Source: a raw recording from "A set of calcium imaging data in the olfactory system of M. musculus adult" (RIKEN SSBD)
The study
In vivo two-photon GCaMP imaging of the adult mouse olfactory system (sensory neuron cell bodies, their axon terminals in glomeruli, and mitral/tufted cell dendrites and cell bodies), comparing activity during nasal airflow (natural breathing, artificial sniffing or continuous flow) and during odors at several dilutions.

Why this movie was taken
It is one of a series of short scans of the dorsal bulb in an anesthetized mouse, showing GCaMP3 in mitral/tufted cell dendrites in glomeruli. No odor is listed; sniff times and the airflow condition are unknown, and no breathing trace is supplied. Both panels show the same 509 x 56 µm strip (0.66 µm per pixel, enlarged 3x). Top: gray fluorescence, fixed contrast, gamma 0.8, lightly smoothed. Bottom: dF/F against the mean of the whole movie, 5 µm Gaussian blur, detector offset not subtracted: black no change, red +12%, yellow +32%, white +60% or more, blue -10%, cyan -20%. Because the baseline is the movie mean, red and blue mean above or below that average, not above rest. 120 frames, 0.061 s apart, 0.0 to 7.3 s. No motion or bleaching correction, so drift or bleaching can also change the colors. Individual glomeruli are not labeled. The recording was not selected for its content and may be uneventful.

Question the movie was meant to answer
Without a listed odor, does mitral/tufted dendrite fluorescence change over these seconds, and if so where, when and with any regular rhythm?

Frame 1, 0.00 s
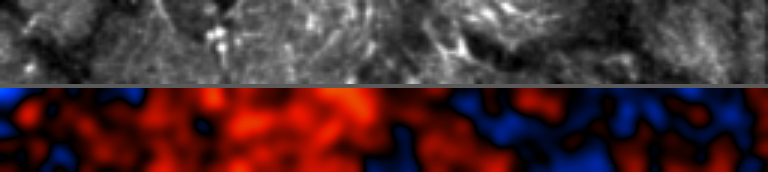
The strip crosses the glomerular layer of the dorsal olfactory bulb, where mitral and tufted cells send their apical dendrites into glomeruli. Each glomerulus is a ball of neuropil in which these dendrites receive glutamate from axons of sensory neurons that share one odorant receptor. Synaptic depolarization and dendritic spikes admit calcium, and GCaMP3 brightens with a lag and decays over hundreds of milliseconds. In other work, nasal airflow alone can drive some sensory neurons, partly through their mechanosensitivity, so dendrites may follow each sniff without odor, while local inhibitory interneurons shape the response. The recording asks whether such activity appears here, and in which glomeruli.

Finely textured dendritic tufts fill broad patches, separated by dim gaps that are probably vessels or glomerular borders; the few bright compact spots and thick processes may be labeled cell bodies and dendrite trunks. Calcium already seems uneven: the large central patch of neuropil, about 100 µm across and so perhaps one or two glomeruli, averages about 9% above its movie mean and its neighbor toward the near end about 4%, while tufts toward the far end scatter weakly around theirs, much as noise would. Uniform bleaching would not favor one patch so strongly, so these dendrites are probably more active than usual, but one frame cannot show whether their calcium is rising, falling or rhythmic.

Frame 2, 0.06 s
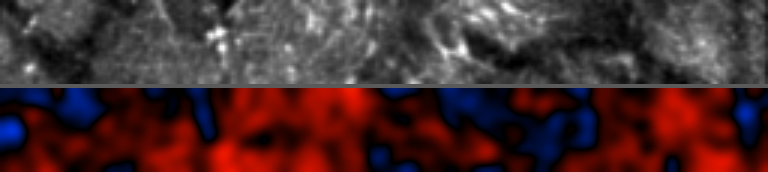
Mitral/tufted tufts in the glomerulus near the far end may be starting to take up calcium. Within one frame, GCaMP3 there went from scattered values around its average to about 6% above it (mostly 2-10%), across the whole glomerulus, about 65 µm wide, and a little way into the dim gap beside it. Because many tufts shift together, shared synaptic drive is a reasonable guess: mitral and tufted cells of one glomerulus receive the same receptor input and are electrically coupled. GCaMP3 can begin to brighten this quickly, but a slight focus change or frame-to-frame noise could do the same, so the rise must persist before it counts as a response.

The large central patch stays above its average, though lower than before, about 6% instead of 9%. Its persistence makes single-frame noise an unlikely explanation and fits calcium lingering or slowly clearing after earlier activity, although the indicator's slow decay would hide any brief pause in firing. No rhythm can be judged yet.

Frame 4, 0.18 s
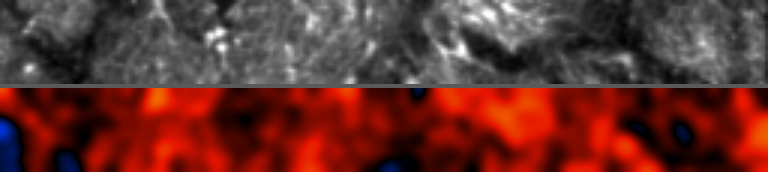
Mitral/tufted tufts in neighboring glomeruli brighten one after another. The far-end glomerulus leads: its rise holds for one more frame, to about 7% above average at 0.12 s, and then eases to about 4%. The bright neuropil between it and the large patch follows, climbing from average to 7% and then to about 11% (locally about 15%) over roughly 75 µm, and tissue at the extreme far edge jumps to about 11% with it. Shared excitatory drive that reaches each glomerulus at a slightly different time, perhaps one airflow-evoked volley, would give this order. The dim gap, probably a vessel, rises with the bright neuropil although few dendrites lie in it, so it probably collects out-of-focus light from dendrites above or below. The fine dendrites stay in register to within about half a micrometer, so sideways movement explains little of this; a focus change could still contribute.

The large patch dips to about 4% above average at 0.12 s and is back near 7% at 0.18 s, so it is not clearing steadily. Because almost the whole strip now sits above its movie average, some of the change may be common to all tissue, from motion or early, pre-bleaching brightness. No sniff rhythm can be inferred from 0.18 s.

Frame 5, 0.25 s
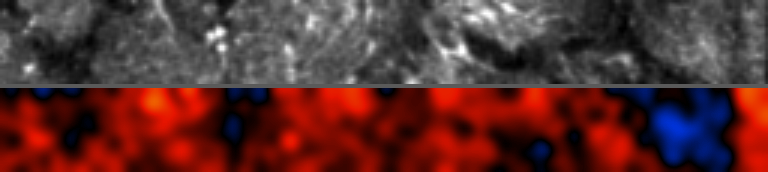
Mitral/tufted tufts in the far-end glomerulus dim together: GCaMP3, falling since 0.12 s, drops from about 4% above average to about 3% below, and to 7% below in its core. Fewer dendritic spikes or local inhibition would lower calcium. In beating heart cells GCaMP3 signals decay in about 0.2 s [PMC4630588], so a fall this quick is demanding, but the movie average is not rest: if these dendrites were already well above rest, the indicator could lose this much in a frame. The fine dendrites do not shift sideways enough to dim a whole glomerulus; a focus change is the main rival.

The neighboring bright neuropil starts down one frame later than the far-end glomerulus, from about 11% to 5% above average, and the adjoining dim gap falls with it, while the extreme far edge is still about 12% up. Adjacent tissue is thus at different points of a rise and fall, which a single movement of the whole bulb would not easily produce. Tufts in the large patch stay about 6% above average, consistent with lingering calcium or early, less-bleached fluorescence. One rise and fall cannot show a rhythm.

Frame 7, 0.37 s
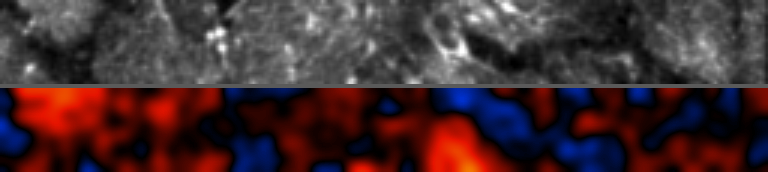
Mitral/tufted tufts in the far-end glomerulus reach the bottom of a swing and turn upward. Their GCaMP3 falls from its high at 0.12 s to about 7% below average at 0.31 s (13% below in places), then returns to just above average at 0.37 s. A fall spread over about 0.2 s and a new rise are compatible with a brief volley, indicator decay and a second volley. The bright neuropil reaches its own low, near average, only at 0.37 s, again about a frame behind. Sideways movement is too small to dim a whole glomerulus this much, so a focus change remains the main non-neural explanation.

Neuropil beside the bright thick processes, about 40 µm across, has held roughly 7-9% above average since 0.18 s, locally near 15%, which could be local dendritic calcium. Tissue just across these processes dims at the same time; that is the bright neuropil in its low phase, though a small shift of these sharp borders could add to it. Tufts in the near-end glomerulus climb frame by frame from about 2% at 0.12 s to 7%, possibly from shared receptor input, and need to hold or decay slowly to count.

The large patch settles to about 1% above its average, consistent with calcium clearing or early bleaching. One full swing is not yet a rhythm.

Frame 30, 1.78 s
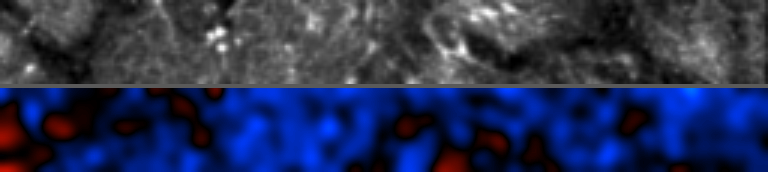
Mitral/tufted tufts in the far-end glomerulus brighten and dim as a unit about every 0.35 s, the first clear rhythm in this field. GCaMP3 peaks at 0.43, 0.80, 1.17 and 1.47 s, 4-9% above average, with lows of 5-9% below between them. The bright neuropil next door repeats the same cycle about a frame later. That is close to 3 Hz, and anesthetized mice breathe at 2-4 Hz, with mitral and tufted cells locked to the breath even without odor [PMC7378796]. Airflow-driven receptor input on each breath, natural or artificial, is therefore the likely pacemaker, although breathing can also shift focus.

The large central patch does something slower. Its tufts peak again, near 6% above average, at 0.86 s, when most of the strip brightens for one frame and part of the change is probably shared. They then slide below average after 1.35 s and are still falling, at about 7% below, by 1.78 s; clearing calcium or weaker drive would fit, and bleaching may add to it.

The neuropil beside the thick processes stays mostly 5-8% above average until about 1.2 s, apart from a dip near 0.67 s, then falls below, so that local elevation lasted nearly a second. Tufts in the glomerulus next to the near-end one rise to 6-7% near 1.3 s and again at 1.59 s, about one breath apart, then fade.

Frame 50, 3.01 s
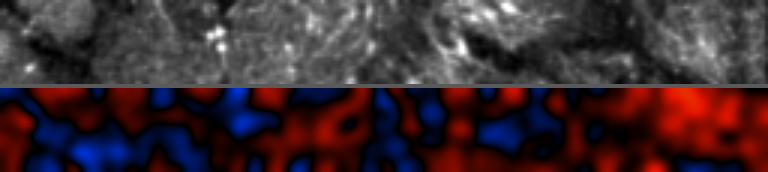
Mitral/tufted tufts in the far-end glomerulus keep cycling about every 0.36 s, and each pulse is larger than the last: the highs rise from about average at 1.84 s to 5% above at 2.21 s, 8% at 2.58 s and 11% at 2.94 s, with lows at 2.02, 2.39 and 2.76 s. Breath-locked receptor input whose calcium builds from cycle to cycle would do this. At 2.88 s the rise fills this one glomerulus, about 65 µm wide, while the adjoining dim gap and bright neuropil are still 4-5% below average; these turn upward a frame later. Neighboring tissue cycling at the same rate but with a fixed delay fits glomeruli with different response latencies better than one movement of the whole bulb.

The large central patch reaches its lowest point so far, about 9% below average at 1.84 s, and then recovers in unequal steps, briefly 2% above near 2.35 s, to about 1% above at 3.01 s. Its low state was temporary, so bleaching alone cannot explain it. The glomerulus next to the near-end one rises weakly, about 2-4%, near 2.3 and 2.76 s, too little and too irregularly to call locked to the breath.

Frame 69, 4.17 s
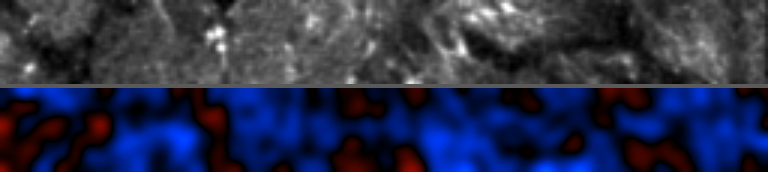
Mitral/tufted tufts in the large central patch drop to their lowest calcium signal yet. GCaMP3, about 4% above average at 3.07 and 3.37 s, falls to about 5% below by 3.56 s and 10% below at 3.86-3.93 s, then recovers to about 3% below by 4.05 s and stays there to 4.17 s. The low stops sharply at the patch's near-end border, where neighboring tufts are only 2-3% below average. Weaker receptor input or local inhibition could cause this; a slow focus shift remains possible, and the recovery argues against bleaching alone. Neuropil at the extreme near edge also sinks, to about 13% below average at 3.99 s, and is back above average at 4.17 s.

The far-end glomerulus pulses through it all, with highs of 6-9% at 3.25, 3.62 and 3.99 s and lows at 3.13, 3.44, 3.80 and 4.11 s, so its period is still about 0.36 s. At 3.56 s its whole neuropil is bright while the bright neuropil and gap beside it are dim, and they follow about a frame later. That repeatable delay between adjacent glomeruli keeps breath-locked synaptic input ahead of movement as the explanation.

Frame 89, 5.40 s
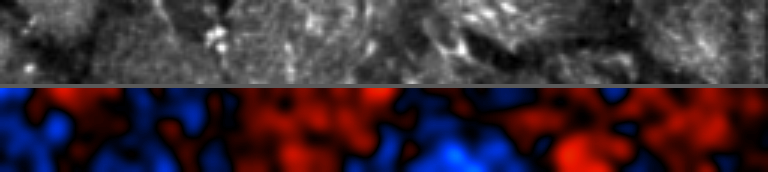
Mitral/tufted tufts in the large central patch show the most calcium-like event so far. GCaMP3, about 3-4% below average until 4.60 s, jumps to 9% above at 4.78 s and nearly 10% at 4.85 s, strongest in the half toward the near end, which averages about 13%. It sags to 2% by 5.03 s, rises again to 8% at 5.15 s, and then holds near 4% through 5.40 s. The two peaks are about 0.37 s apart, one breath at the rate of the far-end pulses. The edge is abrupt: tufts just across the near-end border are only about 2% up. Strong shared receptor input on two successive breaths, leaving calcium elevated, would fit that boundary and spacing, although a focus shift could add to it; most of the strip is slightly bright at 4.78 s.

The far-end glomerulus keeps its pace, high at 4.29, 4.66, 5.03 and 5.40 s and about 10% below average at 4.85 and 5.21 s. The bright neuropil and dim gap again follow by about a frame, deepest at 5.27 s. The two glomeruli therefore receive different drive: the far-end one pulses on every breath, while the central one changes strongly only on some.

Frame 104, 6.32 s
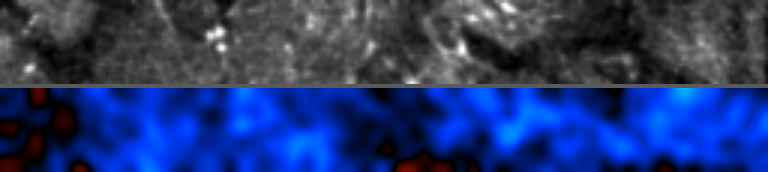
Mitral/tufted tufts in the large central patch lose the elevated calcium signal of the previous second. GCaMP3 stays 4-5% above average to 5.52 s, drops to 5% below by 5.70 s, rebounds to 3% above at 5.89 s, and then slides over about 0.4 s to 9% below at 6.32 s. Waning synaptic drive with indicator decay would fit that slide. The neighboring glomerulus toward the near end is also low throughout, about 9% below at 6.32 s, when most of the strip is dim, gaps included, so a shared focus change or bleaching probably contributes to that last frame.

The far-end glomerulus continues its roughly 0.35 s cycle, high at 5.77 and 6.07 s and low at 5.58, 5.95 and 6.26 s; its highs are now about 5% and its lows 10-12% below average, so the pulses ride on a lower level. The bright neuropil and dim gap peak at 5.77-5.83 and 6.13 s and bottom at 5.64, 6.01 and 6.32 s, still about a frame behind. The unbroken pace and fixed delay support breath-locked input to both.

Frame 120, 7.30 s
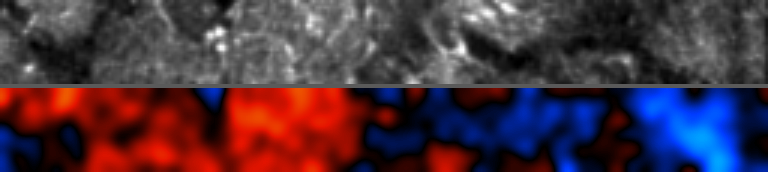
Mitral/tufted tufts in the large central patch recover in breath-spaced steps. Their GCaMP3, still about 9% below average at 6.44 s, peaks at about 1% above at 6.62 s, 8% at 6.93-6.99 s (strongest at the near-end border) and 9% at 7.24-7.30 s, with dips to 4% below at 6.75 s and 3% below at 7.12 s. Bleaching cannot be the whole explanation. Peaks about 0.33 s apart suggest that this patch has joined the breathing rhythm for a few cycles. The drop after 6.99 s is fast for GCaMP3 unless calcium stood well above rest, so a focus change may add to it. In the last frame the two neighbors toward the near end also rise, to about 5-6%, and the movie ends before their decay can be tested.

The far-end glomerulus is high at 6.44, 6.75 and, weakly, 7.12 s, and low at 6.62 and 6.93 s and again in the last frame, about 11% below average. Fluorescence thus varies glomerulus by glomerulus, with a steady roughly 2.85 Hz rhythm at the far end that is probably paced by airflow, although no breathing trace confirms it.

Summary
Mitral and tufted cells of one glomerulus share receptor input and are electrically coupled, so synaptic drive should raise calcium across their tufts together. Here GCaMP3 changes in blocks that match the neuropil. The far-end glomerulus, about 65 µm wide, brightens and dims about every 0.35 s (2.85 Hz) from start to end: 21 highs, averaging about 15% peak to peak, with rises near 160 ms and falls near 190 ms. The bright neuropil beside it, with its dim gap, keeps the same pace about 65 ms later and somewhat more weakly, and the near half of the strip barely follows (about 1-3% to either side of average). The large central patch, about 100 µm across, varies more slowly: about 9% above average at the start, 9-10% below near 1.84, 3.93 and 6.3-6.4 s, and 8-10% above at 4.78-4.85, 5.15, 6.93-6.99 and 7.24-7.30 s. These returns rule out bleaching alone.

Sideways movement cannot produce the rhythm: the tissue stays within about 0.7 µm, and a 0.5 µm shift would change a whole glomerulus by less than 1%. In the far-end glomerulus, bright and dim phases show nearly the same dendrites scaled up or down. A focus change is harder to exclude, but one rigid movement would not easily give adjacent glomeruli a fixed delay with a sharp border.

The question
Yes. Without a listed odor, fluorescence changes in specific glomeruli, with a regular rhythm near 2.85 Hz in the far-end glomerulus and the neuropil beside it throughout the movie. The central patch changes irregularly over about half a second to seconds, with peaks about one breath apart near 4.8-5.15 s and from 6.6 s on. The rate falls within the 2-4 Hz breathing of anesthetized mice, in which many tufted and some mitral cells follow the breath without odor [PMC7378796]. Three other strips from the series also carry a rhythm near 2.86 Hz in limited patches. Airflow-driven calcium is therefore the best reading, but without a breathing trace the link to sniffs is inferred, and the movie cannot tell natural breathing from artificial sniffing.

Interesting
1. The far-end glomerulus probably receives receptor input on every breath. I am very confident in the rhythm and moderately confident that calcium is its main cause, since the swings are large for an indicator as slow as GCaMP3 and need a sustained level above rest. Record breathing and a calcium-insensitive fluorophore, then block the nostril or decouple nasal airflow from chest movement.

2. Adjacent glomeruli keep the same pace with a delay of about 65 ms. Different receptor sensitivity to airflow, a different mix of mitral and tufted dendrites, or local inhibition could set it. I am confident in the delay, not in its origin. Image faster, and label sensory axons in the same glomeruli to see whether the delay is already in the input.

3. The central patch moves as one unit, its two halves rising and falling together, yet is slow and only sometimes follows the breath. Slowly varying drive, inhibition or summed sniff responses could do this; focus drift is the rival. Its slow changes show no reliable opposition to the far-end glomerulus, so this movie gives no support for lateral inhibition between them. Correct for motion in three dimensions, image longer, and block glutamate receptors locally.

